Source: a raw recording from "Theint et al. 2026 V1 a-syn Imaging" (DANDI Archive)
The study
Lewy body dementias involve alpha-synuclein aggregates in cortical neurons and impaired visual perception. The authors inject primary visual cortex (V1) of Thy1-jRGECO1a mice with alpha-synuclein pre-formed fibrils, which seed aggregates, or a control solution, and image the awake mice through a cranial window over the following months.

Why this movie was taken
It is one of many recordings of spontaneous or grating-evoked activity, made to compare treatments and times. Here the head-fixed mouse faces a black screen, 2 months after injection; no stimulus is given. The file does not say which injection it received. Upper layers of V1 are filmed. jRGECO1a, a red calcium indicator, brightens in neurons and their processes when they fire; it does not report aggregates. Left: fluorescence. Right: same field, dF/F against each pixel's 30th percentile in this clip, black 0% to white +86%; faint flickering grain is photon noise. Pixels 1.1 µm. The clip is a 59.6 s excerpt (150 frames, 0.4 s apart), each averaging 4 raw frames taken at 10 Hz, so fast events are blurred. Frames were rigidly aligned and smoothed; motion in depth remains and bleaching is uncorrected.

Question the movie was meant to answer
Which neurons in this field are active without visual stimulation, how often, and how strongly?

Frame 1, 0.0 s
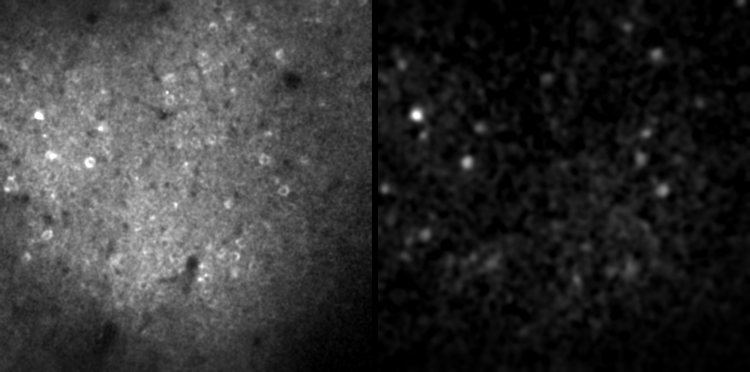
Layer 2/3 of V1 probably fills this field: in Thy1 lines the indicator is carried mostly by projection neurons, which excite one another and are restrained by largely unlabelled interneurons. Many somata appear as rings because jRGECO1a sits in the cytoplasm and is kept out of the nucleus by its export signal. The haze between them is neuropil, the dendrites and axons of many cells, and the dark gaps are probably blood vessels crossing the plane. When a neuron fires, calcium enters through voltage-gated channels, binds the indicator and brightens it, then is pumped out. In visual cortex the signal halves in about 0.1-0.2 s in Thy1 lines [PMC6181368] and about 0.4 s after viral expression [PMC4846379], so a burst becomes a glow lasting one to three of these frames.

With only a black screen in view, firing should come mainly from recurrent, thalamic and arousal-related input. The recording asks which cells fire this way, a balance that seeded alpha-synuclein could disturb, though this mouse's treatment is unknown.

Activity is now sparse. One soma stands near the top of the dF/F scale, another is moderately raised, and about a dozen scattered cells are weakly raised, while most visible somata and the neuropil stay near baseline. The strongest cell is probably in or just after a burst; a single frame cannot show whether it is rising or decaying.

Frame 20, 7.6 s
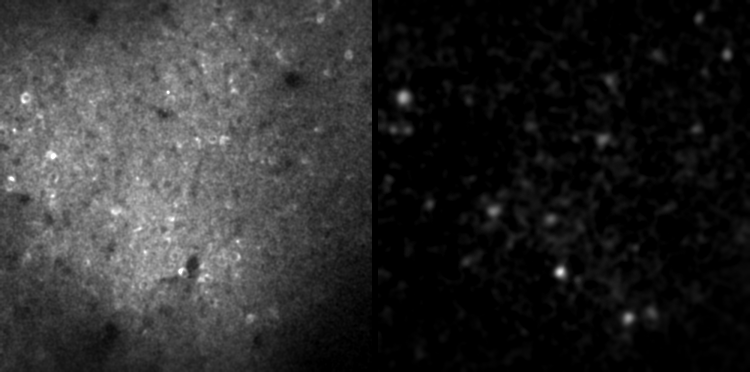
The network hands activity from one small set of neurons to another rather than keeping the same cells firing. The soma that was strongest at the start is back near baseline by 0.8-1.2 s. A second cell still glows at 1.2-1.6 s but has faded by 2.4 s, consistent with a longer or later burst. The strongest sustained response then comes from two somata on one side of the field: one at the very edge reaches about +70% and stays high from 2.4 to 3.2 s, and a larger one some 50 µm away rises to about +50% over the same time. Both are back at baseline by 5.2 s. A cell below the lower vessel fires twice at 4.8-5.6 s, and by 7.6 s the strongest are one beside that vessel, one near the field edge and one deeper into the dim region, all quiet at first.

The neuropil also fluctuates: raised in part of the field at 2.4 s, almost silent at 5.2 s, raised broadly at 6.4 s. The ring-shaped somata keep their contrast throughout, so shared synaptic input or arousal is a better explanation than movement in depth, and because the signal falls and recovers, bleaching cannot explain it.

The larger soma of the pair is so bright that it saturates the fluorescence view. It therefore looks bright even when quiet, and its firing is read from dF/F.

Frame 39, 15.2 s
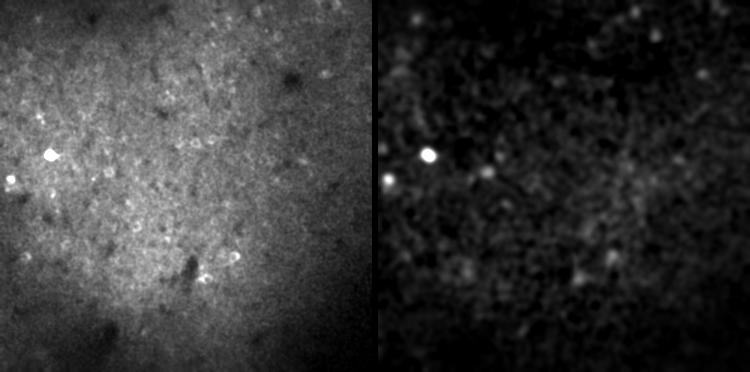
One neuron breaks the pattern of brief turns and stays active for several seconds. It is the larger soma of the pair that fired together near 3 s. Silent at 10.0 s, it fires at 11.2 s (+65%), is almost back to baseline by 12.4 s, fires again at 12.8 s, and from 14.0 s stays near the top of the scale through 15.2 s. Since jRGECO1a normally fades within a frame or two, this plateau probably needs repeated bursts. Its partner at the field edge joins by 14.0 s and strengthens to about +75%, perhaps through shared input.

The cell beside the lower vessel is quiet again by 8.8 s, a mid-field soma fires one brief strong burst at 8.4 s, and another that was active at 7.6 s reappears at 12.8 s, so some neurons are reused after several seconds.

The neuropil goes nearly silent at 11.2 s, then rises broadly by 15.2 s, perhaps from shared input or arousal. The ring-shaped somata lose about 15% of their contrast by 15.2 s, so some movement may contribute.

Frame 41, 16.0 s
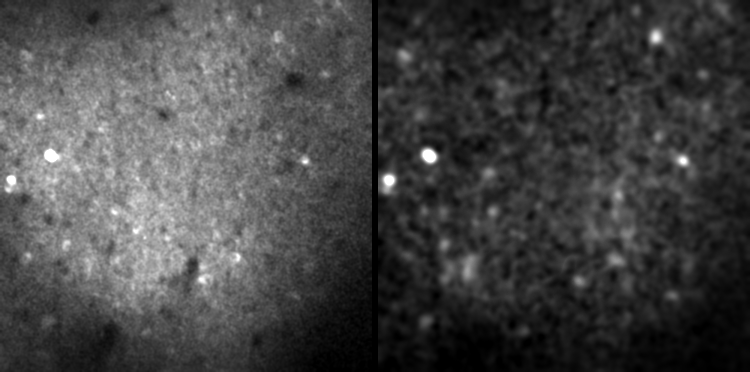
The network recruits more neurons while the sustained pair keeps firing, and the whole neuropil rises with them. The long-active soma stays near the top of the scale and its partner at the field edge strengthens further, so calcium entry is still matching or outpacing clearance in both. A third cell, in the upper field, climbs from weak at 15.2 s to strong at 16.0 s, consistent with accumulating spikes. A fourth, toward the opposite edge from the pair, is near baseline at 15.6 s and bright one frame later, as an abrupt burst would look. Meanwhile a moderately active soma near the pair fades.

Neuropil now spreads into upper regions that were almost silent at 15.2 s, which a rise in arousal or shared input could produce. However, several ring-shaped somata fade from raw fluorescence as others appear, so the brain has probably moved slightly in depth, perhaps because the mouse moved. That makes the neuropil rise and the abrupt new cell less certain than the sustained pair.

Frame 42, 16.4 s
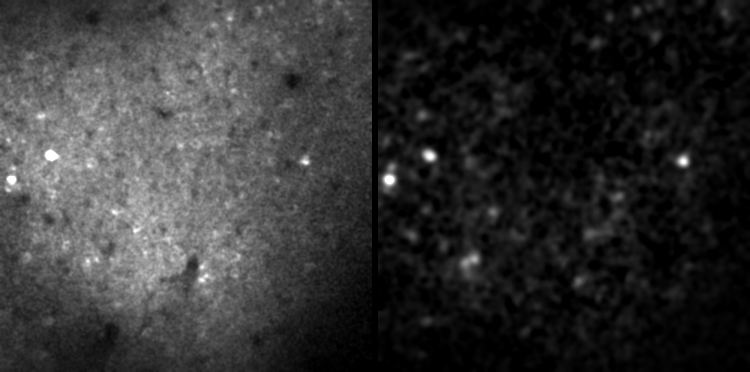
The broad activation collapses within 0.4 s, through real decline and a return to sharper focus together. Most of the neuropil rise is lost, and the strong upper-field neuron drops from about +76% to +19%. jRGECO1a can fade this fast: its signal halves in roughly 0.1-0.4 s in visual cortex [PMC6181368; PMC4846379], so the missing afterglow does not prove movement. Movement is nevertheless real here, because the ring-shaped somata, which had lost about a quarter of their contrast at 16.0 s, regain more than half of that loss, and fine bright spots and a vessel's outline sharpen. The two contributions cannot be separated in the neuropil.

Three neurons stay bright through the change. The long-active soma weakens only slightly, while its partner stays at the top of the scale. The abrupt new cell on the opposite side is still at about +76%, which makes a genuine burst there likely. The upper-field cell climbed over several frames before it fell, as firing would look, but part of its rise may have been blur or a shift in depth.

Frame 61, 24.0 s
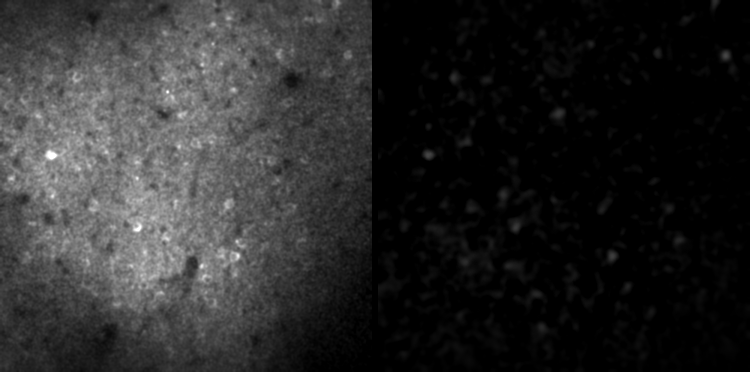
The sustained episode ends and the network returns to brief turns by different neurons, but first a third cell joins it. A soma about 40 µm from the long-active one, silent at 16.0 s, jumps to about +80% at 16.8-17.2 s, dips, and fires again at 18.0 s. The long-active soma stays strong through 18.0 s, is near baseline by 18.8 s, and is moderately raised again from 22.0 to 23.6 s before weakening by 24.0 s. Its edge partner has faded by 17.6 s and does not rejoin, so any shared drive does not keep them locked together. Ring-shaped somata have regained their usual contrast by 16.8-17.6 s, so the tissue has settled after the movement near 16 s.

Other cells take over: one near the upper vessel at 18.8 s, a mid-field cell strongly at 19.6 s, then two widely separated ones at 20.0 s, one with a glow around it, perhaps its dendrites. Neuropil rises broadly at 20.0 s while the rings keep their contrast, so shared input or arousal is the more plausible cause here. By 24.0 s only scattered weak signals remain, a quiet spell that bleaching alone would not explain.

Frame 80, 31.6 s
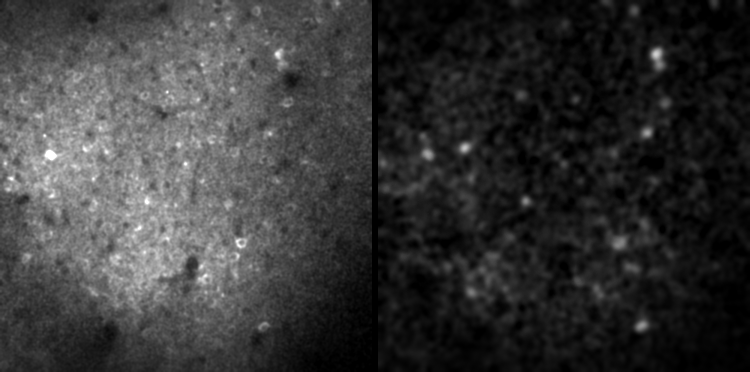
The network continues its brief turns, then many cells and the neuropil brighten together at 31.6 s. The long-active soma rises at 24.8 s, reaches the top of the scale at 25.2 s and is near baseline by 26.4 s, one strong burst rather than another sustained episode. It then stays silent until 30.8 s, so its activity comes in spells. Different cells follow: one strongly at 26.0 s, still weakly raised at 26.4 s, two moderately around 27 s, and others at 28.0 and 29.2 s. Neuropil is raised in one part of the field at 25.2 s and mostly in another at 28.0-29.2 s, perhaps reflecting local input, before near-silence at 30.4 s.

By 31.6 s about eight scattered somata are clearly raised, with weaker signals in others and in much of the neuropil, as shared input or arousal could produce. Somata become conspicuous as they brighten, but the resting rings keep about 95% of their contrast and none is lost, no more change than the added haze would cause. Movement in depth is therefore not needed to explain the rise. The long-active soma joins from 31.2 s at about +50%.

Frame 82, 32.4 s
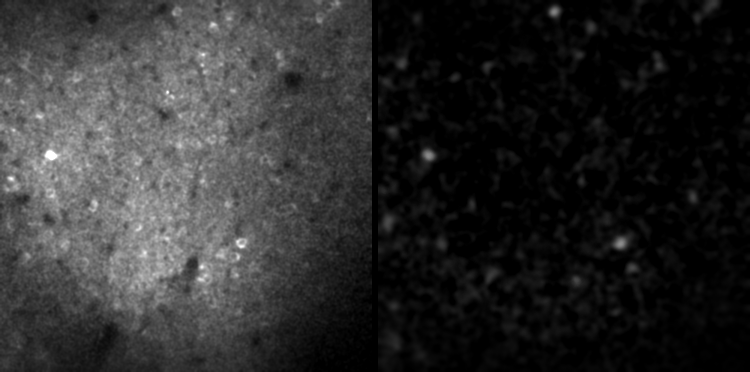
The broad activation breaks up within 0.8 s as most neurons stop firing and clear their calcium, while a few go on. The long-active cell's neighbour falls from about +57% to +15% in one frame, and several other scattered somata fall to a third or half. That is about the pace expected from jRGECO1a, whose signal halves in 0.1-0.4 s in visual cortex [PMC6181368; PMC4846379], and the resting rings keep their contrast, so movement in depth is not needed. The cell beside the upper vessel declines more slowly, as continued spiking would look. A ring-shaped soma flares only at 32.0 s, and another near the upper edge appears at 32.4 s, probably single short bursts.

The long-active soma climbs to about +66% at 32.0 s and weakens to about +42% by 32.4 s, a short burst followed by clearance. A ring-shaped soma near the lower vessel holds a steady +40% through all three frames, so it probably keeps firing.

Neuropil falls stepwise to near silence, as waning shared input would look.

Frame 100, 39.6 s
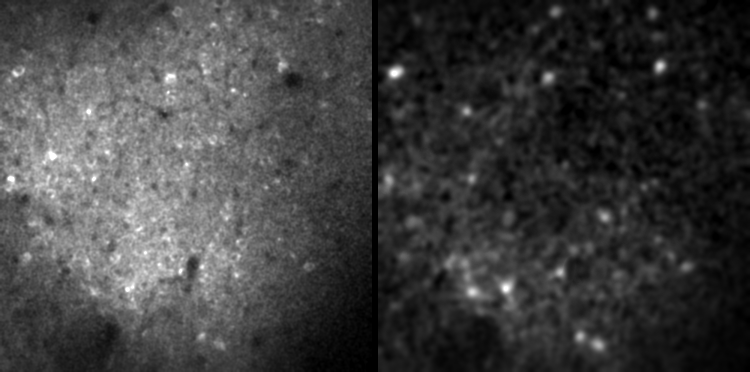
The network keeps to brief, sparse turns for most of this interval, then surges at 39.6 s. A soma beside the upper vessel reaches the top of the scale at 33.6 s and is weak one frame later, a strong burst. The long-active soma is moderately raised from 33.2 to 34.0 s, with its edge partner joining at 33.6 s, then goes silent for about four seconds. One cell near the long-active soma fires at 35.6 s, and at 36.4 s two upper-to-mid-field cells fire strongly together as the neuropil rises. Single, weaker cells follow at 37.2 and 38.4 s, with neuropil raised only in the upper field at 37.2 s, perhaps by local input.

At 39.6 s about ten scattered somata exceed +50%, many more are weakly raised, and neuropil brightens across the field, especially in its lower part. The rings near the lower vessel dim against this haze but remain, and ring contrast falls no more than the haze predicts, so shared input or arousal recruiting many cells is the likelier reading. Some of the cells begin to rise one frame earlier, which also fits firing. The long-active soma shows little dF/F, so it does not join clearly.

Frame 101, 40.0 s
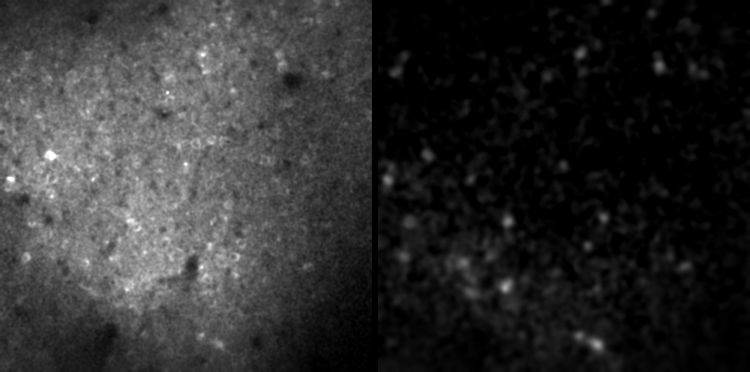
The surge collapses within 0.4 s as most of the recruited neurons stop firing together. The strongest soma, near the upper-left field edge, falls from the top of the scale to about +20%, and others drop to between a fifth and a half of their signal. A fall of this size in one frame fits jRGECO1a, whose signal halves in 0.1-0.4 s in visual cortex [PMC6181368; PMC4846379]. The ring of the strongest soma fades from raw fluorescence with its calcium, because resting jRGECO1a is dim, so its disappearance is not evidence of movement. Resting rings elsewhere change only as the haze over them lifts. Neuropil falls to near silence except for a faint remnant in the lower field, so any shared drive was brief.

A soma in the lower field and a pair near the bottom edge decline more slowly, as continued firing or slower clearance would look. Two somata are stronger now than at 39.6 s, probably firing late. The long-active soma and its edge partner are only weakly raised, with no clear burst.

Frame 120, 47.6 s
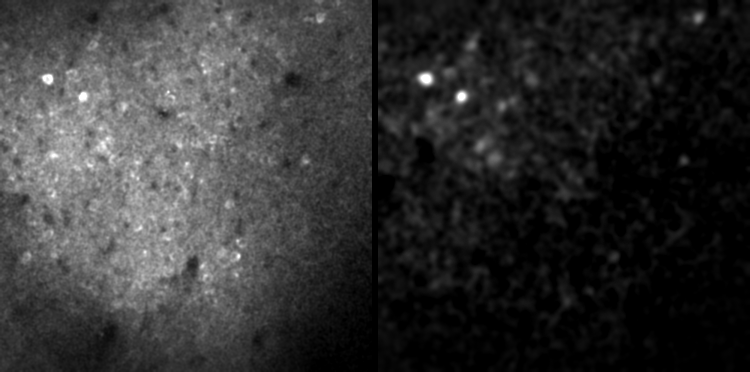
The network alternates sparse firing with quiet, broken by a moderate, scattered activation, and then two neighbouring neurons fire strongly at 47.6 s. About ten somata and broad neuropil are raised at 42.4 s, while the long-active soma sits slightly below its own baseline. That needs no movement: its baseline is taken from a cell that fires often, so a truly quiet moment falls below it, and the resting rings keep their contrast. The strongest event follows beside the upper vessel, where the soma that fired at 33.6 s returns to the top of the scale at 43.2-43.6 s and fires again, less strongly, at 45.6 s. The long-active soma fires briefly at 43.6 s (about +54%). By 46.4 s almost nothing is active.

From 46.0 to 47.6 s the long-active soma and its edge partner stay quiet together, a spell of silence rather than a sudden shift. Meanwhile one of the two bright neurons, which had already fired at 44.4-44.8 s, climbs from 46.8 s to the top of the scale at 47.6 s as spikes add up. Its neighbour rises later but just as strongly. Neuropil grows around this pair over the same second, perhaps through local input or their own dendrites.

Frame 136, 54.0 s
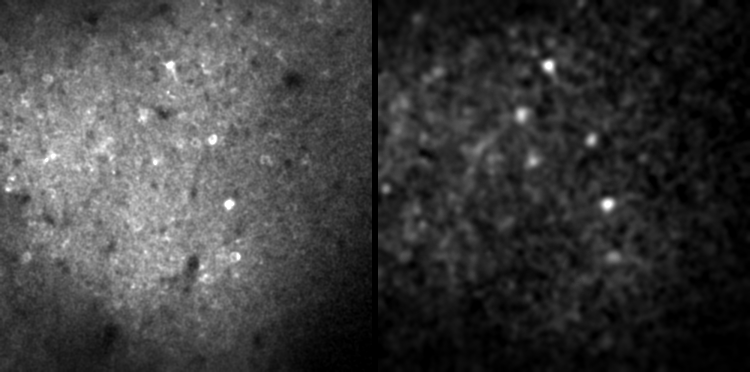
The network again passes firing from cell to cell, with one brief joint burst, then activates more widely at 54.0 s. Both neurons that were strong at 47.6 s fade in steps to baseline by 48.8 s, as calcium clearance would look. A soma beside the upper vessel is at the top of the scale at 49.2-49.6 s. The cell beside the small central vessel begins to rise at 50.8 s, and at 51.2 s it saturates together with a second cell across the field and a third at about +79%, with two more above +50% and the neuropil raised. All five are near baseline by 52.0 s, so the shared drive, if that is what joined them, lasted under a second. The upper-vessel soma fires again at 52.4 s, with the long-active soma at about +60%, before near-silence at 52.8-53.6 s.

At 54.0 s about six somata brighten strongly and neuropil rises broadly, as shared input or arousal could produce. The central-vessel cell is among them, silent in between, so it fired twice. Another shows a thin process joined to its soma, probably a dendrite carrying calcium. Resting rings lose no more contrast than the neuropil haze predicts, and the long-active soma is dim simply because its 52.4 s burst has cleared.

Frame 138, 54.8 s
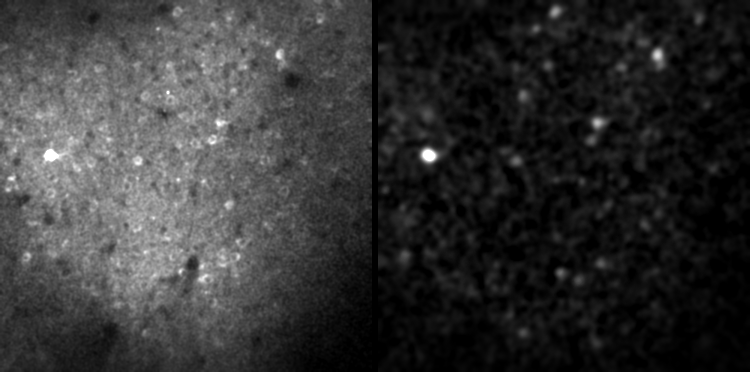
The broad activation breaks into separate turns, and the long-active soma takes over with a strong burst. Near baseline at 54.0 s, it reaches the top of the dF/F scale at 54.4 s and is still there at 54.8 s, where the ceiling hides its true peak. Its edge partner is only weakly raised at 54.4 s and gone by 54.8 s, so the two again fire largely apart.

The soma beside the upper vessel saturates at 54.4 s and is still strong at 54.8 s, its fifth burst near the top of the scale in this clip. The cells that led at 54.0 s decline in steps over both frames, several from about +60-85% to +25-50% and then to +30% or less, which is the pace of calcium clearance. The soma with the process stays high for two frames before dropping in the same way; its disappearance from raw fluorescence follows its calcium and does not require movement. Two somata near the lower vessel peak at 54.4 s as the others fade, probably firing late.

Neuropil falls by about half to two thirds over these frames but has not gone silent, as waning shared input would look.

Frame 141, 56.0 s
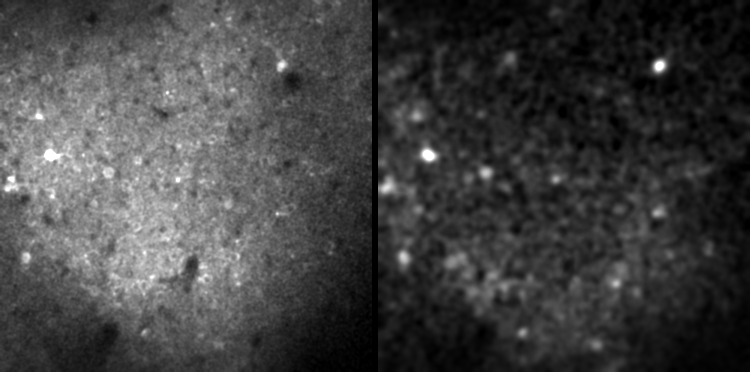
The long-active soma clears one burst and fires another, while the rest of the network goes from near silence to a broad activation. Its signal steps down from the top of the scale at 54.8 s to about +30% at 55.6 s, consistent with clearance as firing wanes. One frame later it is back at the top.

At 55.6 s almost no other cell is raised and the neuropil is near baseline. By 56.0 s about ten somata exceed +50%, many more are weakly raised, and neuropil rises across the field, most in its lower part. Near the upper vessel the strongest cell is not the one that fired at 54.4 s but its immediate neighbour, roughly 13 µm closer to the vessel. It had been weakly raised at 55.2 s, so a real burst is likely. The edge partner joins, together with an even stronger soma just below it, and another cell lower on the same side and one near the lower vessel rise too.

Shared input or arousal could recruit these cells together. Resting rings dim by about 15% as the haze grows but do not vanish; a slight shift in depth could add to this without explaining the surge.

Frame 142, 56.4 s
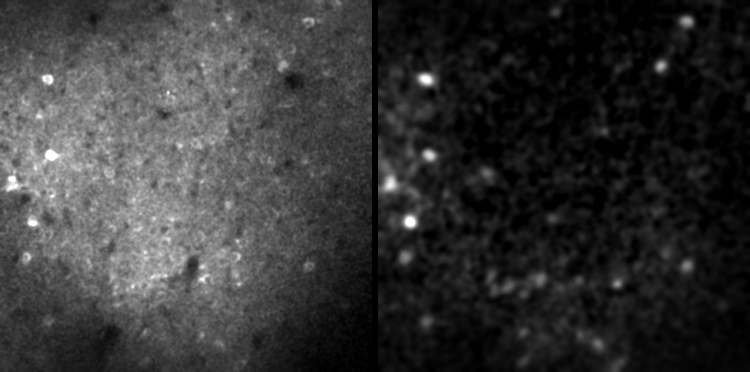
The broad activation shrinks within 0.4 s as many neurons clear calcium, while two new ones take over. Neuropil loses more than half of its rise, leaving a patchy remnant near the lower vessel. Cells that peaked at 56.0 s in mid-field and lower on the long-active cell's side fall to between half and two thirds of their signal, the pace of clearance, and resting rings regain contrast as the haze lifts.

The long-active soma drops from the top of the scale to about +68%, consistent with clearance after its second burst. The upper-vessel cell weakens from the top of the scale to about half, again as clearance would look, and the cell near the lower vessel fades only modestly.

Two somata on the same side as the long-active cell, one above and one below it, now dominate at the top of the scale. The upper one is the neuron that fired strongly at 47.6 s, seen as a faint ring at rest, so it lies in the plane and is probably firing rather than drifting into view; the lower one was already weakly raised at 56.0 s. The edge partner and the soma just below it stay moderately to strongly raised, making their continued activity credible.

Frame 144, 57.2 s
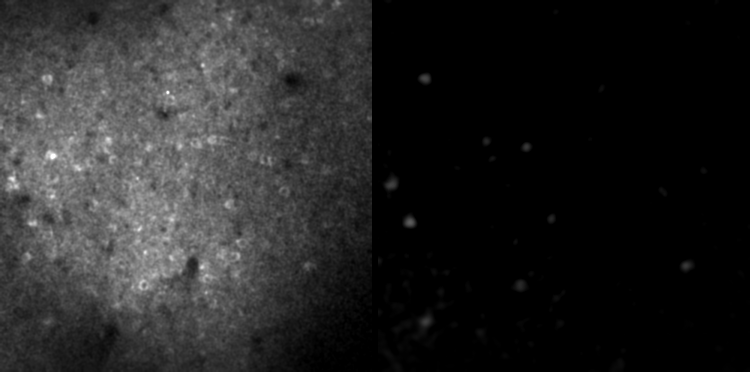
The two somata that took over at 56.4 s did fire, and their calcium is now being cleared. Both stay at the top of the dF/F scale through 56.8 s, then fall to about +20-27% by 57.2 s while still visible in raw fluorescence. The upper one remains as a clear ring, so loss of focus is a poor explanation for its decline.

The long-active soma clears its second burst, reaching about +20% at 56.8 s and baseline at 57.2 s. At the field edge the partner declines, and the soma just below it more slowly. The upper-vessel cell steps from about half the scale to +10% at 56.8 s and then baseline, an ordinary decay after a burst. A mid-field soma brightens at 56.8 s, probably with a short burst, and is weak by 57.2 s.

At 57.2 s even the background grain drops out of dF/F. The whole field, vessel shadows included, has dimmed by roughly 10% below its usual level, while the rings keep full contrast. Movement in depth is therefore unlikely; less collected light, perhaps with unusually quiet neuropil, would fit. It exaggerates the last fall and the apparent neuropil silence.

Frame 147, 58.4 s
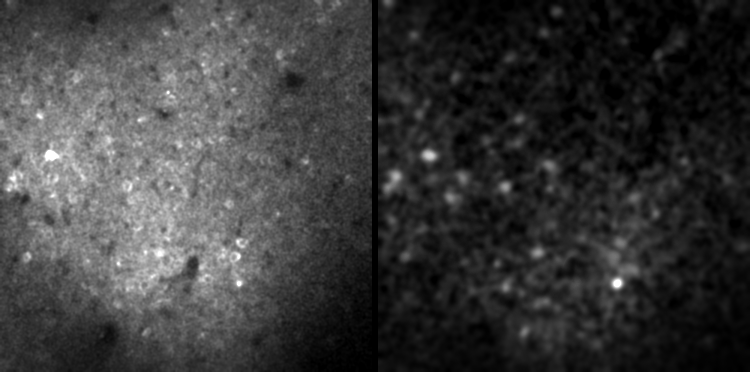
The network recruits a new broad activation, led by the long-active soma, which is firing again. At about +28% at 57.6 s, it climbs over two frames to about +67% at 58.4 s, as calcium from successive spikes would add up. Its edge partner is only weakly raised, while the soma just below the partner reaches about +40%, so the overlap at the edge involves both cells.

A compact cell or thick process near the lower vessel, which also fired at 56.0-56.4 s, rises from 57.6 s to the top of the scale at 58.4 s. This second response makes genuine firing likely. Faint streaks and neuropil glow around it may be its dendrites or local input. Neighbouring rings brighten slightly, and resting rings elsewhere lose no more contrast than the haze predicts.

The soma nearest the upper vessel peaks at 58.0 s and fades, consistent with clearance. One just below the long-active cell peaks at 58.0 s and halves by the next frame, as a short burst would.

Background grain returns by 57.6 s, so the 57.2 s dimming was brief. Shared input or arousal could drive the neuropil rise that follows.

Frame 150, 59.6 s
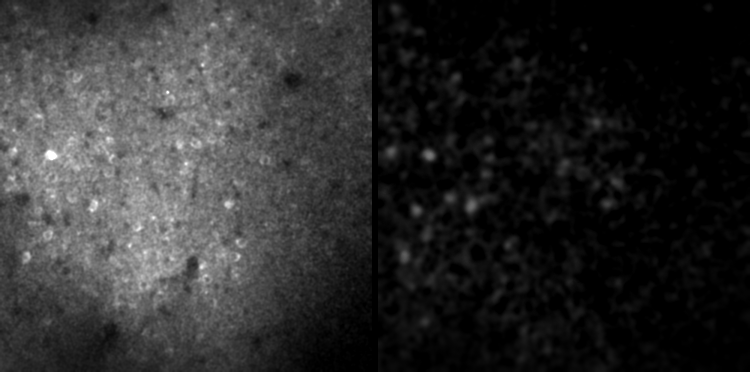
The long-active soma completes another burst while the wider activation holds for two more frames and then ends abruptly. Its signal saturates the dF/F scale at 58.8 s, then steps down to about +37% by 59.6 s, so calcium clearance as firing wanes is the likeliest cause. At the field edge its partner fades by 59.2 s, while the soma just below the partner lingers weakly.

The neuropil and dozens of weakly raised cells stay up through 59.2 s, with the members changing. The compact cell near the lower vessel falls to about +54% at 58.8 s and +29% at 59.2 s, a stepwise decay typical of clearance. A soma beside the long-active one flares only at 58.8 s, and a pair near the lower vessel rises only at 59.2 s. Resting rings keep their contrast, so these are probably short bursts rather than changes of focus.

At 59.6 s the neuropil drops to baseline in one frame. Background grain thins mainly on the side away from the long-active cell, where brightness is slightly below its usual level, so part of the silence there could be optical. Across the clip, the long-active soma is the clearest repeated responder, followed by one soma beside the upper vessel; most other cells fire briefly, once or twice.

